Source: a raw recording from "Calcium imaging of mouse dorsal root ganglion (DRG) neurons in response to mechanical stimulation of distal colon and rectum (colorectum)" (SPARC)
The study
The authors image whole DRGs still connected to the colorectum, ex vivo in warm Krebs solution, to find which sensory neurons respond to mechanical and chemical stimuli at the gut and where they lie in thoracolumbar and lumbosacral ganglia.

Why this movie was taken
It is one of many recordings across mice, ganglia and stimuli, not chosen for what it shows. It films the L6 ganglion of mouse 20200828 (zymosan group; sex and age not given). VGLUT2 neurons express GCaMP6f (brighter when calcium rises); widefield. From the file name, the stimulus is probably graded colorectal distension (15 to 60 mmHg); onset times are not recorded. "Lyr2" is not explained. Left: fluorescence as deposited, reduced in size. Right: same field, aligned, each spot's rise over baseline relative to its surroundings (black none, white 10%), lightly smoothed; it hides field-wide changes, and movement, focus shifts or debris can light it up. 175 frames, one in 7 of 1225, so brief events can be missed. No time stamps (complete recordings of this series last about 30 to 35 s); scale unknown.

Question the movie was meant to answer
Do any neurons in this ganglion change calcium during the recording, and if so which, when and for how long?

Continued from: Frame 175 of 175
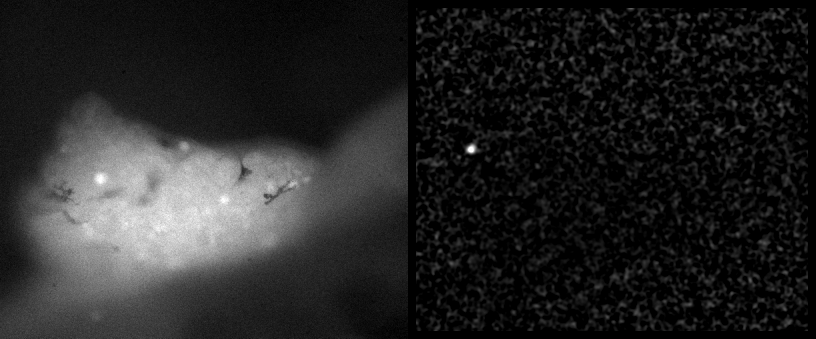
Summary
VGLUT2 sensory neurons in this L6 ganglion carry signals from the periphery to the spinal cord. Spikes reaching a soma open calcium channels, and GCaMP6f brightens until pumps and mitochondria clear the calcium.

The ganglion itself appears to record the stimulus. It shifts slightly four times, at about frames 7 to 31, 40 to 64, 73 to 97 and 105 to 129. A graded-distension recording from another mouse shifts at the same frames, and a mucosal-shear recording does not. Each shift lasts 25 frames, which equals the published 5 s pressure steps (PMC6513768) at 0.2 s per frame, a 35 s recording. They are probably the steps from 15 to 60 mmHg, although pressure was not logged here.

Two small neurons are already active at frame 1. The one beside the brightest soma falls from frame 13 and reaches baseline by about 31. It loads again from frame 90, peaks near 105, falls steeply from 135 and keeps a small tail to the end. The deeper neuron fires to about frame 35, dips, jumps at 41, decays by 50 with a tail past 60, and fires again from about 145 to the end, with a pause near 159. A third neuron, farther toward the upper tip and outer edge, emerges faintly from about 159 and strongly from 170.

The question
Yes, three neurons change calcium, and the blurred patch near the upper tip is probably a fourth. Beside the brightest soma: frames 1 to about 20 with a tail to 30, and 90 to about 157 plus a tail (4 to 6 s and about 13 s). Deeper: 1 to about 54 with dips, and 145 to about 171 (about 11 s and 5 s), with weak tails. Third: faint from about 159, strong from 170 to the end (at least 1 s). The patch is raised from frame 1 to about 90, then again at 107 to about 118. Frames 1, 40, 44, 105, 110, 163 and 175 show this best.

The movie answers partly: sites and order are clear, the earliest onsets and last offset are missing, and brief events may be skipped. A distension response is not established for the three clear neurons, because none follows all four steps.

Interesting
1. Much of the firing ignores the probable pressure steps. The first neuron and the deeper one are active before the first shift, the first neuron's second bout climbs through the rest gap at frames 98 to 104, and the deeper and third neurons fire after the last shift. This could be spontaneous discharge, perhaps sensitised by zymosan, or after-discharge. Confidence is moderate for the timing, low for the cause. Test: record long unstimulated baselines in zymosan and control mice with pressure logged, then cut or block the colorectal nerve.

2. Two events do follow a shift. The deeper neuron jumps at frame 41 and then adapts, and the patch rises at 107 and fades while the fourth shift is held. In a companion recording, apparently of this ganglion at another focus, the patch's site holds a soma that fires strongly at the same step. That cell may answer only high pressure. Confidence is moderate for the patch, low for the deeper neuron. Test: repeat the steps at the focus of that soma, in random order.

3. Activity passes nearly in sequence: the first neuron fades as the deeper one starts (145 to 153), then the third rises as the deeper one fades (165 to 170). This could be chance, different thresholds, or signalling through satellite glia. Confidence in any link is low. Test: compare many bouts with time-shuffled data, and block gap junctions or purinergic receptors.

